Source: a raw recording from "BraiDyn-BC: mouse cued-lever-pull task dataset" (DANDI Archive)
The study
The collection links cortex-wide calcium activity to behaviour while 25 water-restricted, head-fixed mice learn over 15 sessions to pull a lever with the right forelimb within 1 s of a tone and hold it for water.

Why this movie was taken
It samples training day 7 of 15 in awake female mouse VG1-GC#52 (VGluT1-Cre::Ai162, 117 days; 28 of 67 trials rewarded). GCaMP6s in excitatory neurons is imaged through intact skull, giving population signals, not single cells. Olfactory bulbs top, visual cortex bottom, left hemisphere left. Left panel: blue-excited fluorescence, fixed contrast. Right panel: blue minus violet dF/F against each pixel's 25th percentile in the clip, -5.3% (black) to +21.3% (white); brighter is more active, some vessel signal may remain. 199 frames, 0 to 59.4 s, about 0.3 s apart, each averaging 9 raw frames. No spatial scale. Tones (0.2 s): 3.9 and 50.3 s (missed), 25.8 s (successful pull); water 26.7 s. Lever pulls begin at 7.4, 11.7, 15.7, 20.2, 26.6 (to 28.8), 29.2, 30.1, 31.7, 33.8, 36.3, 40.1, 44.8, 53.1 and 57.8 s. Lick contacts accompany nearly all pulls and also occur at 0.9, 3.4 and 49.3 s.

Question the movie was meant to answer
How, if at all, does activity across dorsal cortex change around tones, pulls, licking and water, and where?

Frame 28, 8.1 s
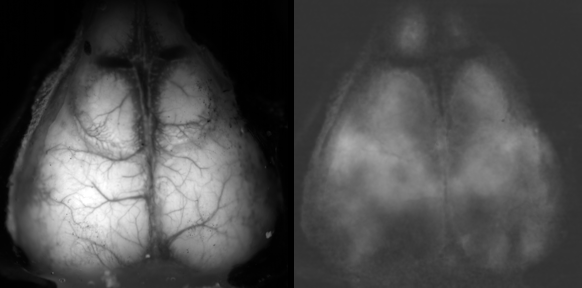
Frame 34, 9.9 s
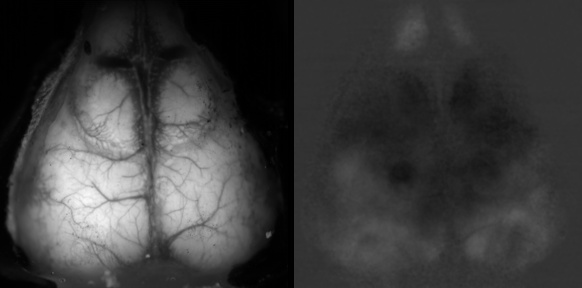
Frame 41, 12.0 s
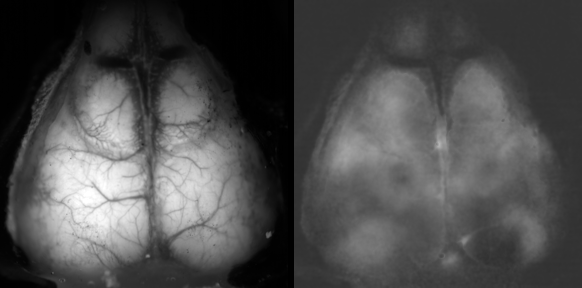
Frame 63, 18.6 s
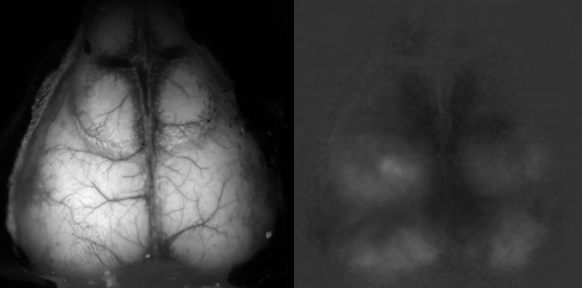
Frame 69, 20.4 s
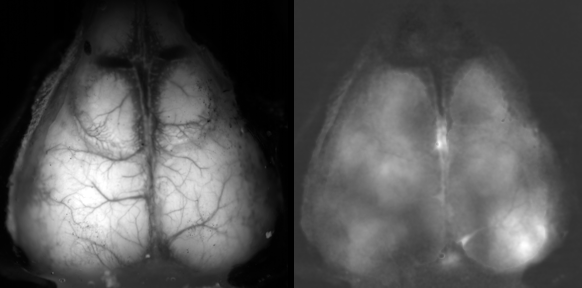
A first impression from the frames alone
Bulb activity before a pull may separate pulls with a frontal lead from pulls without one. The notes treat the bulbs as a late, post-action signal. Sorting frames by pull type suggests a pre-action relation too. Before or at pulls with a frontal lead, the bulbs are at or below baseline (6.6, 20.1, 25.2 and 27.0, 52.5 s; near baseline at 11.7 and 57.6 s). Before most pulls without a lead they are still active (15.0, 31.5, 35.4, 44.1 s; moderately at 33.9 s). Time since the last action does not explain everything: the pulls at 15.7 and 44.8 s follow gaps of 4.0 and 4.7 s, as long as those of lead pulls, yet both lack a lead and both follow active bulbs. The 40.1 s pull is an exception, with quiet bulbs and a retrosplenial rather than frontal lead. The inference is that sniffing or exploration and a quiet preparatory state are alternative routes into a pull. Bulb glutamatergic cells are driven by breathing in other work, so held or slowed breathing during preparation is a possible cause.

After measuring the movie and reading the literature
Quiet smell centre before frontal pulls: one mouse
In one mouse's one-minute clip, the olfactory bulbs were quieter just before 10 separate lever pulls the more the frontal cortex was active, but none of three other mice clearly showed this, and breathing, the suggested cause, was not measured.

The decisive tests are missing or went against a general claim. Breathing, face and pupil data could not be examined, and none of three other mice with pulls clearly repeated the result. What stands is narrower: in one mouse, over 10 separate pulls, quieter olfactory bulbs went with stronger frontal activity in about the last second.

That part is visible. At 6.6, 20.1, 25.2 and 52.5 s both frontal patches light up while the bulbs are dark or near baseline. Rank correlation is -0.81 for 10 pulls, -0.74 with two lick-only events and -0.69 when frames touching onset are excluded. It holds in each bulb, each frontal patch and each half of the clip. Motion is at most 0.05 px and the uncorrected blue trace matches the corrected one.

It is also fragile. Shifted 0.3 s earlier it is -0.37, 0.6 s earlier +0.29, so it is closer to coincidence in time than prediction; 0.3 s averaging and slow indicator decay prevent finer ordering. All 14 pulls together give only -0.35, because four crowded pulls have active bulbs and raised frontal signal. Several windows and regions were tried on about a dozen events.

The two-route idea fails elsewhere. One mouse gives a same-sign but alignment-dependent value (-0.20 to -0.65); the other two are positive, one reaching +0.75 (p 0.02) in a shorter window. In rec_16130753 quiet bulbs precede five onsets without a frontal lead and one with.

A simpler account is that the bulbs report recent movement and arousal. They trail sensorimotor cortex by 0.6-0.9 s in 4 of 4 task mice and follow recent body movement in 3 of 4. The source paper says bulb traces match pupil dilation around pulls; another study reports less movement before self-initiated pulls; sniff bursts raise bulb calcium without odour. In the main clip earlier movement predicts active bulbs (+0.69) and less frontal activity (-0.50); allowing for it leaves -0.53, so movement explains part, not all. A fall of bulb signal before actions exceeds chance in only two of four mice, so I do not claim it generally.

The residual may be chance in a one-minute excerpt or a mouse-specific preparatory quieting of the bulbs. I found no paper reporting the latter and rate it about 10%. Slowed or held breathing as its cause is untested.

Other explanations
(1) Chance coincidence of two slow event-locked signals. For: 10-12 events, sensitive to 0.3 s, 0 of 3 repeats, opposite sign in one mouse. Against: leave-one-out, clip halves, both bulbs agree; 1.1% of shifts. ~27%.
(2) Real bulb-frontal opposition (e.g. slowed or held breathing in preparation) in some mice. For: residual survives controls; focal negative ALM seed maps in the main clip, rec_16130903 and weakly the day-2 clip of the main mouse; idle frames r -0.73 in rec_16130903. Against: idle r only -0.15 in the main clip, +0.39 and +0.68 in the other two mice; no breathing data. ~13%.
(3) Correction, motion, averaging or excerpt artefact. Against: blue-only r 0.99, motion <=0.05 px. Not excluded: blue-only still holds haemodynamics, and bulb pixels are dim and damped (slope 0.42). The clip-based 25th-percentile zero sets what is called 'below baseline' but cannot change rank correlations. The 0.3 s bins and GCaMP6s decay blur order, so the relation cannot be placed before or after frontal onset within ~0.3 s. A 1-minute excerpt can create a chance relation (counted in 1). <5% for the rest.
(4) Time since last action alone. Against: partial -0.72.

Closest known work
Nearest: PMC12307678 (opened): same dataset, bulb follows pupil time course around pulls. Left as new: the per-pull inverse bulb-frontal relation, seen in one mouse only.
PMC9671502 (opened, passages): self-initiated pulls, widefield cortex; activity changes seconds before pulls and mice 'tended to decrease their body movements prior to a lever pull'. No bulb relation in the passages returned.
PMC9298976 (opened, passages): rats, MFB stimulation; sniffing and M1 gamma rise before locomotion, the opposite direction; different species, trigger and signal.
PMC3610170 (opened, passages): awake bulb mitral/tufted calcium rises with sniff bursts even in clean air; no motor cortex.
PMC13738511 (only an abstract-length text was available): resting cortex-wide rotation phase predicts cued pulls; no bulb mention in the text returned.
PMC8285666, PMC6893036: search abstracts only, not opened.

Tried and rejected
Violet correction and motion as cause. Gap, posterior cortex, hindlimb-cortex history and load as full explanations in the main clip: weaken at most. My earlier statement that bulbs fall before most actions generally is narrowed: above chance in 2 of 4 mice. Subtracting mean cortex from ALM gives more negative values (main -0.79; rec_16130903 -0.60; rec_16130753 -0.62 at p 0.08, reaching -0.67 p 0.050 in bout windows of 1.0 and 0.7 s; rec_16131099 +0.21), but this is partly built in since bulb and posterior cortex covary. Frame-wise bulb-ALM: -0.24, -0.40, +0.22, +0.37; day-2 same mouse -0.17; anaesthetised +0.19. In rec_16130903 an earlier window (-1.6 to -0.6 s) gave -0.68, p 0.042, the opposite timing to the main clip, and its null median is already -0.40, so that coupling is not pull-specific. One frame near 13 s (large ALM transient) affects its result. Regions in other mice were hand-placed by analogy, not atlas-registered. Windows and regions were tried without multiple-test correction.

